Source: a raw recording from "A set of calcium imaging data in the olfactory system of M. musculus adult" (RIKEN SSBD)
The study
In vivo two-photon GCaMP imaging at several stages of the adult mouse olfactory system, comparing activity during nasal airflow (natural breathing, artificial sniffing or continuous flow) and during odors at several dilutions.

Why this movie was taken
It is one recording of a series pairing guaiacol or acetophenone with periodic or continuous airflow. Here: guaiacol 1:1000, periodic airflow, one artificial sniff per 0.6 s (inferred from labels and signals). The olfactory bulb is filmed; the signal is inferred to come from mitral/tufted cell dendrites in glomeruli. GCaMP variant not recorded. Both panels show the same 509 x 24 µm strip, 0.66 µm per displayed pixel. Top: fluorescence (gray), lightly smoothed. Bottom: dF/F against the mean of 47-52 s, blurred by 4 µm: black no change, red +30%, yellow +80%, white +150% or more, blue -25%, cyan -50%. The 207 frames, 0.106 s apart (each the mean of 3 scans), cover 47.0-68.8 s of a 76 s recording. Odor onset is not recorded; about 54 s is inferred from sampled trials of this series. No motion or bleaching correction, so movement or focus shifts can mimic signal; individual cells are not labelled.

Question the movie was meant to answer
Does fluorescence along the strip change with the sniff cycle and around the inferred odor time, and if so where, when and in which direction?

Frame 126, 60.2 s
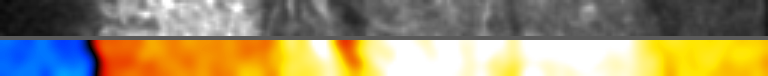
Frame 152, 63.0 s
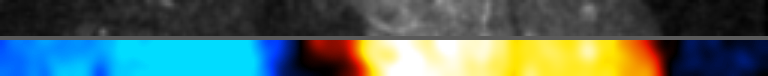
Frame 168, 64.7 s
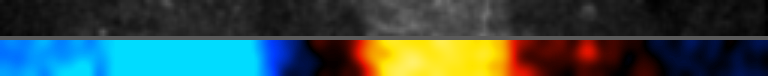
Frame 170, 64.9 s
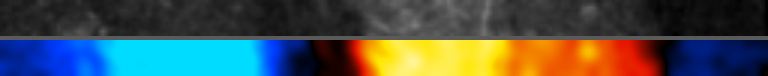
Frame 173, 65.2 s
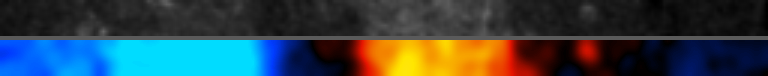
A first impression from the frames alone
The tuft's high resting brightness largely disappears after odor, so much of it was calcium from ongoing drive, not only more indicator. Seen: from about 61.9 to 64.9 s the main tuft is at or below -50% (the scale clips there). In raw fluorescence its texture and steep edge almost vanish, and it looks nearly as dim as tissue that was always dark. The edge is partly visible again by 68.8 s. The notes treated the tuft as bright at rest. Inference: airflow probably kept its dendritic calcium tonically raised, so the 47-52 s mean was a driven state. The deep 'suppression' may then be an unmasked undriven floor plus any true inhibition.

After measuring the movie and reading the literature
A bright glomerulus dims sharply after odor
After a guaiacol pulse, one glomerulus in a mouse's olfactory bulb that looks bright at rest fades for a few seconds to about the level that nearby dim tissue had before the odor, so much of its resting glow probably reflected ongoing calcium activity and not only more of the indicator protein.

What is missing comes first: this dataset has no period without airflow, no nose block and no red marker, so the cause of the resting brightness cannot be tested directly. The evidence is one glomerulus in one field, over six trials.

A glomerulus can look bright because it holds more indicator or because its neurons are active. The left-central tuft is bright before odor, but that rest is not quiet: in each 0.6 s sniff it swings from about 21 to 55 display units. Guaiacol raises it to 60 on average. After offset it decays and stays at 9-13 from about 63 to 65 s (-57% raw, -74% with display black as zero). The colour panel is clipped over 98% of the tuft in frames 151-170, but the gray panel is not. The tuft then matches what the neighbouring gap was at rest (21.9 versus 21.4). The gap dims too, however, and at the same moment the tuft is still about twice the gap in display units (10.7 versus 5.5). Edge contrast falls to 18%, and a faint copy of the texture remains. The first reader's description holds, though its start frame is early.

The dimming is physiological. The tuft shifts by at most 0.25 px, neighbours stay bright and sharp, and it partly recovers. It occurs after odor in 3 of 3 guaiacol trials and 0 of 3 acetophenone trials, where the tuft dims only during the odor. The right glomerulus still followed sniffs at 62-65 s while the tuft's modulation fell about twentyfold, so airflow had not stopped.

The best support for the reader's idea is convergence. Rest differs (39.3 and 38.4 with sniffs, 23.0 with continuous flow), yet fitted floors are 10.5, 10.8 and 10.0, on scales matching within about 5%. The continuous trial gets there more slowly (tau 1.28 s versus 0.6 s). I infer, at about 85%, that a large share of resting brightness is activity-dependent; some indicator contrast clearly remains.

Two parts are unproven. Only the sniff-locked component is tied to airflow; the steady part could be intrinsic, and in rats blocking the olfactory nerve left spontaneous bulb activity unchanged (PMC3166066). And the floor may be actively inhibited, not merely undriven.

The nearest paper opened, PMC13066794, already reports seconds-long suppression of odor-excited glomeruli after odor; PMC3610170 already links resting fluorescence to ongoing activity. What is left is a numerical caution: the apparent depth of suppression depends on airflow mode (-57% versus -37%) for a similar floor. The presumed source, Iwata et al. 2017, was not accessible.

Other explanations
1. Focus shift or motion (about 3%). Against: texture shift <=0.25 px between rest and floor in the tuft and <=0.75 px in other structures tested over the same pair; mid and soma structure matches between odor and floor (r = 0.98); neighbours stay bright; 0 of 3 acetophenone trials show it.
2. Bleaching (about 1%). Against: partial recovery within the trial and full rest in 144.
3. Display or clipping artefact (about 2%). The clip hides depth, but the unclipped gray panel shows the fall. Offset leaves the exact fraction uncertain.
4. Indicator abundance alone (about 4%). Against: more than twofold swing per sniff at rest, floor under the trough. A residual share is supported (slope 0.24).
5. Airflow stopped at 62-65 s (about 2%). Against: the right glomerulus stays sniff-modulated.
6. Floor actively inhibited and so below the no-airflow level (about 40%, compatible with the main explanation, untested).
7. Steady part of rest intrinsic or centrifugal (about 35%, compatible, untested). Olfactory-nerve lidocaine in rats left spontaneous bulb spiking and its respiratory locking in place (PMC3166066).

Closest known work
Nearest opened: PMC13066794 (passages read). Mouse M/T glomerular two-photon GCaMP6f; ON-responding glomeruli are suppressed for seconds after odor, and odor-suppressed ones are released. Same kind of event. Left as new: raw-fluorescence depth against neighbours, and a similar floor under periodic and continuous airflow; neither was seen in the passages read.
- PMC3610170 (passages read): glomeruli follow sniffs in clean air; resting fluorescence is higher awake than anesthetised (1.14 vs 1.0), put down to spontaneous activity. Same: rest contains activity. Differs: state comparison, no post-odor floor.
- PMC8059884 (passages read): suppressive M/T calcium responses usually go with glutamate below baseline, read as reduced excitatory drive. Differs in method and timing.
- PMC3166066 (passages read): nerve block did not reduce spontaneous spiking in rat bulb; counts against a purely receptor-driven rest.
- PMC4585128 (passages read): minutes-long, peripheral reduction of evoked responses after 30 s odor; not resting level.
- PMC3578271 (passages read): OFF and inhibited juxtaglomerular cells; no spontaneous neuropil transients except with deep breaths.

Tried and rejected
- Absolute brightness across odors: rejected; the black point differs (about 11.5 in guaiacol, 16-20 in acetophenone movies).
- Positive-side dF/F regression for the black point: gave lower values in periodic trials (8.5-10.5 in the tuft); negative side used because that is where the floor is.
- Continuous-flow rest as a no-drive reference: rejected; 141 falls well below its own rest (23.0 to about 10).
- Airflow interruption, shift and bleaching: measured and rejected. No identical consecutive frames (minimum difference 1.25).
- Projection or averaging: each frame is the mean of 3 scans of one strip, with light smoothing, and traces average regions. That can soften the edge and mix in glow from neighbours (probably part of the gap's dimming) but cannot make a 110 px region fall and recover over seconds. The excerpt ends at 68.8 s, so full recovery within the trial is not seen.
- All ten literature searches used; the presumed source was not found.

